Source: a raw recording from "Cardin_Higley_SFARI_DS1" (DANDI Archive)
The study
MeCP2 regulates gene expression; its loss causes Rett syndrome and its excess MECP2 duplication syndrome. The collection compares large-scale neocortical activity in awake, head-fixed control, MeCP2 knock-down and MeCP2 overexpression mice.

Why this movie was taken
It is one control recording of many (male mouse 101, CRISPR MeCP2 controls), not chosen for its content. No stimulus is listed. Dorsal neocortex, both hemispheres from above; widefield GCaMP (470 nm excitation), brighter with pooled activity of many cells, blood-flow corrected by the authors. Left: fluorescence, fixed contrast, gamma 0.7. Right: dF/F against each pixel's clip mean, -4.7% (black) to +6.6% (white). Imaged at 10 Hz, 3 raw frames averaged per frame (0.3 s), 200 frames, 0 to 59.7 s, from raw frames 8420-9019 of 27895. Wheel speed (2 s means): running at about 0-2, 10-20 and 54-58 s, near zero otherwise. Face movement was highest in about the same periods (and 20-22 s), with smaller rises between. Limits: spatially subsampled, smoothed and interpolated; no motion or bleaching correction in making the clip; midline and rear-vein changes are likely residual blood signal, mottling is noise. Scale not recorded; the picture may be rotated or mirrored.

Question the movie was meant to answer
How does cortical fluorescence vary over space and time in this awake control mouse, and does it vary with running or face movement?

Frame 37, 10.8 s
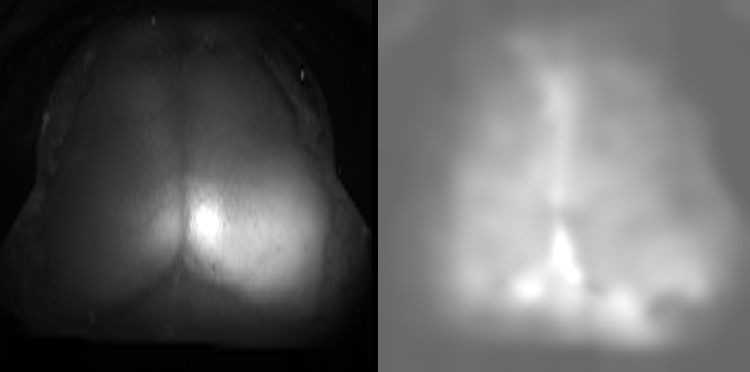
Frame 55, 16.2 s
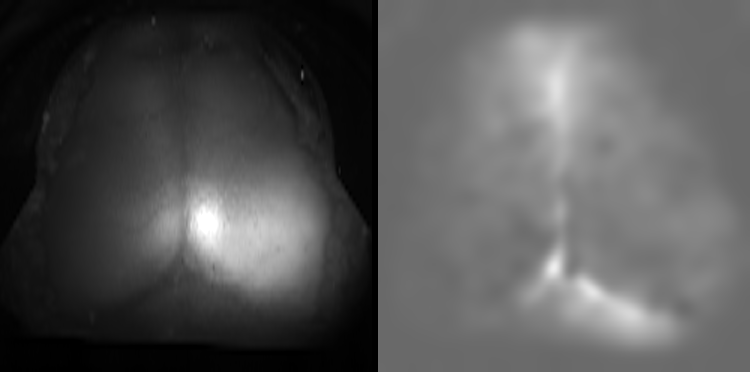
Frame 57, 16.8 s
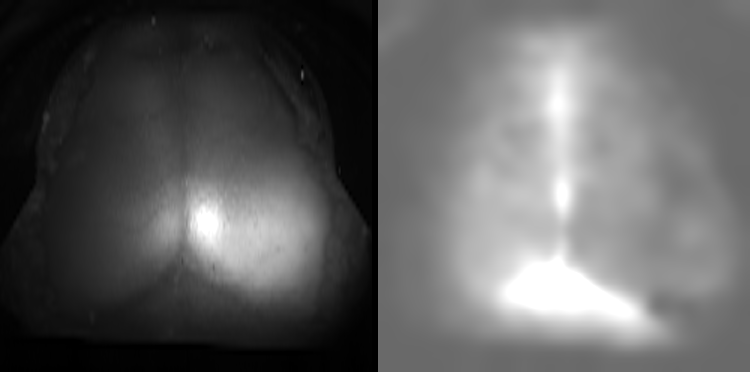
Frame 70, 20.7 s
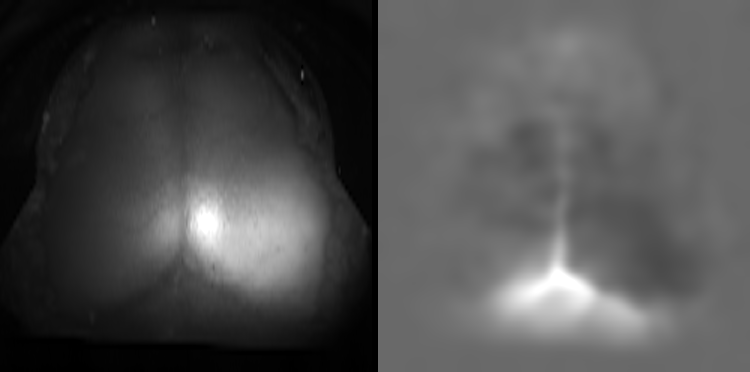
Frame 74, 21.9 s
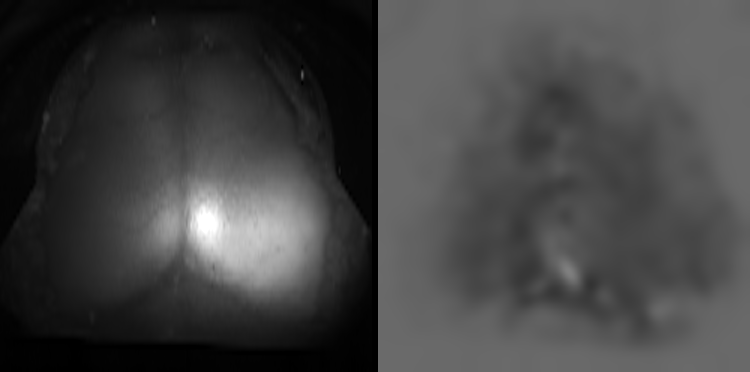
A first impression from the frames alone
Two separable maps: an even bilateral rise, followed within about a second by a vein-centred, lopsided plateau. Seen: at 54.0 s cortex is high and fairly even on both sides while part of the confluence is still dark relative to it. At 54.3 s the sinus and confluence are near or beyond the display limit, and by 56.1 s the map is dominated by veins and the dimmer hemisphere. Run two similarly goes from a broad map including lateral cortex at 10.8 s to a vein-centred one at 11.7-13.5 s, although its veins brighten early. The resting rises at 42.6 and 44.1 s show the even map without a strong venous one. The low at 32.4-37.5 s resembles the vein-centred map inverted. Inference: the even map is probably mainly calcium and the vein-centred one mainly residual blood, so the size of the running response may depend strongly on which part of a bout is averaged. This would matter for comparing MeCP2 genotypes.

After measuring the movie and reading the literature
Veins keep brightening after cortex in running mouse
At all four run starts recorded in one mouse, cortex and large veins brightened together and over the next few seconds the rear veins grew brighter relative to cortex, probably from blood signal left in the data, but a second mouse did not show this in its rear vein.

The decisive tests could not be run: there was no haemodynamic reference channel, GFP-only animal, full recording or focus measure. What follows is therefore a pattern in brightness, with its cause inferred.

When mouse 101 starts to run, cortex and large veins brighten together. Over the next few seconds the rear veins outgrow the cortex. With one fixed rule, their ratio rises in 4 of 4 run starts over two sessions; in this movie it goes from 2.18 to 3.59 and from 1.71 to 3.55 [38]. In mouse 103 it falls in 2 of 2, although the anterior sinus agrees there [38]. So the rear-vein claim belongs to one mouse.

The first reader's sharper picture, an even calcium map followed by a separate vein map, does not hold. Veins rise about twice as much as cortex from the start and look level because they begin lower [30,38]. Both rest rises contain veins, with single frames up to 3.4 times cortex [24,38]. One mode holds 93.9% of variance and the second 3.3% [12]. Half-rise lags are 0.2 and 0.7-0.8 s with 0.3 s sampling, and none is seen at the last run's end [16].

A leaky sum of cortical activity describes the slow vein excess here (R2 0.79 to 0.96, above every surrogate) [24] and the left-right imbalance (0.33 to 0.72) [38]. Weights transfer between the two sessions [24]. Against this, surrogates are marginal in the other session (p=0.04-0.07) [24,38], and in mouse 103 the term worsens the rear-vein fit [24]. The imbalance is mixed: in run 2 the right fades more than the left, in run 3 the left rises [10].

Could processing have produced it? Averaging three frames limits lags to 0.3 s; subtracting the clip mean made the onset map look more even; display limits exaggerated the plateau; 5-pixel smoothing spreads vein signal into cortex; and a 60 s excerpt gives two complete run starts. Using pre-run baselines and un-clipped values removes the second and third effects, and the ratio change remains [38]. The authors' blood correction could itself have produced the vein signal. Measured in-plane shift is too small, yet correlates with vein brightness (r=0.92), so focus change stays open [35].

I favour residual blood signal on a real cortical rise (about 65%). The nearest result opened is Eyre et al., PMC11931294: running lowers haemoglobin in large draining and meningeal veins [26,32]. The dataset record already warns of residual blood there [9]. What remains new is small: within one mouse's bouts the vein excess and hemisphere balance depend on the time averaged. Its effect on MeCP2 comparisons is untested.

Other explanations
1. Brain motion out of plane or focus change (about 12%). For: in-plane shift correlates with vein brightness (r=0.92) [35]; z-motion not measurable. Against: in-plane shift predicts -0.1% versus +8.1% [35].
2. One mode plus display clipping (about 10%). For: 93.9% in one mode, short lags, no lag map [12,16]. Against: ratio grows in 4 of 4 run starts of mouse 101 with un-clipped values [38].
3. Vein and cortex both neural or optical: cortical light scattered over veins, or truly lateralised sustained activity, with cortex adapting (about 9%). For: right cortex fades in run 2 [10], and a falling denominator alone raises the ratio. Against: slow term is vein-shaped [24]; in run 3 late cortex is not lower than early (3.48 versus 3.16%) [35].
4. Uniform stray light or offset error (about 4%). Against: slow term in absolute counts is not uniform [24]; off-brain change 0.1-0.3% [10].

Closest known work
NEAREST: PMC11931294 (opened [19,26,32]), Eyre et al. 2025, 2343 running events in 40 mice: fast HbT decrease in sagittal draining and meningeal veins, sustained only in meningeal ones. Same: running-linked change in large veins, compatible sign. Differs: haemoglobin reflectance in a local window, not corrected GCaMP; no hemisphere comparison; draining-vein dip recovers within 5 s. Left as new: only that in corrected GCaMP, in one mouse, the vein excess outgrows cortex within a bout, with a left-right imbalance.
PMC12119086 (opened [20,25,33]), 2025: GFP-only mice show fluorescence changes at running onset; sagittal sinus suspected of contributing differently. Differs: uncorrected GFP.
PMC10592480 (passages [37]): HbT follows filtered, delayed neural activity. Differs: measured HbT, jRGECO1a.
PMC5003860 (passages [36]): vascular compartments separated by time course, GCaMP with haemodynamics. Differs: sensory stimulation in the passages read.
PMC11177117 (passages [34]): hardware; no running-vein result in passages read.

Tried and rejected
Whole-trace lag map: near zero everywhere [12]. Phase-correlation motion estimate: had no positive control, and its control run failed on a library argument [24,30]; replaced by a gradient regression that passed [35]. Uniform added light: not supported by absolute-count maps [24]. Slow drift: quadratic trend did not fit the veins [38]. Rear-vein lag in every running mouse: rejected, mouse 103 leads by about 0.06-0.15 s at one or both onsets [16] and its ratio falls in 2 of 2 [38]. My earlier wording that one hemisphere gains further while cortex levels off: withdrawn, since the left fell in run 2 [10]. Late ratio for the short rest rises: unusable, cortex had already returned near baseline [38].

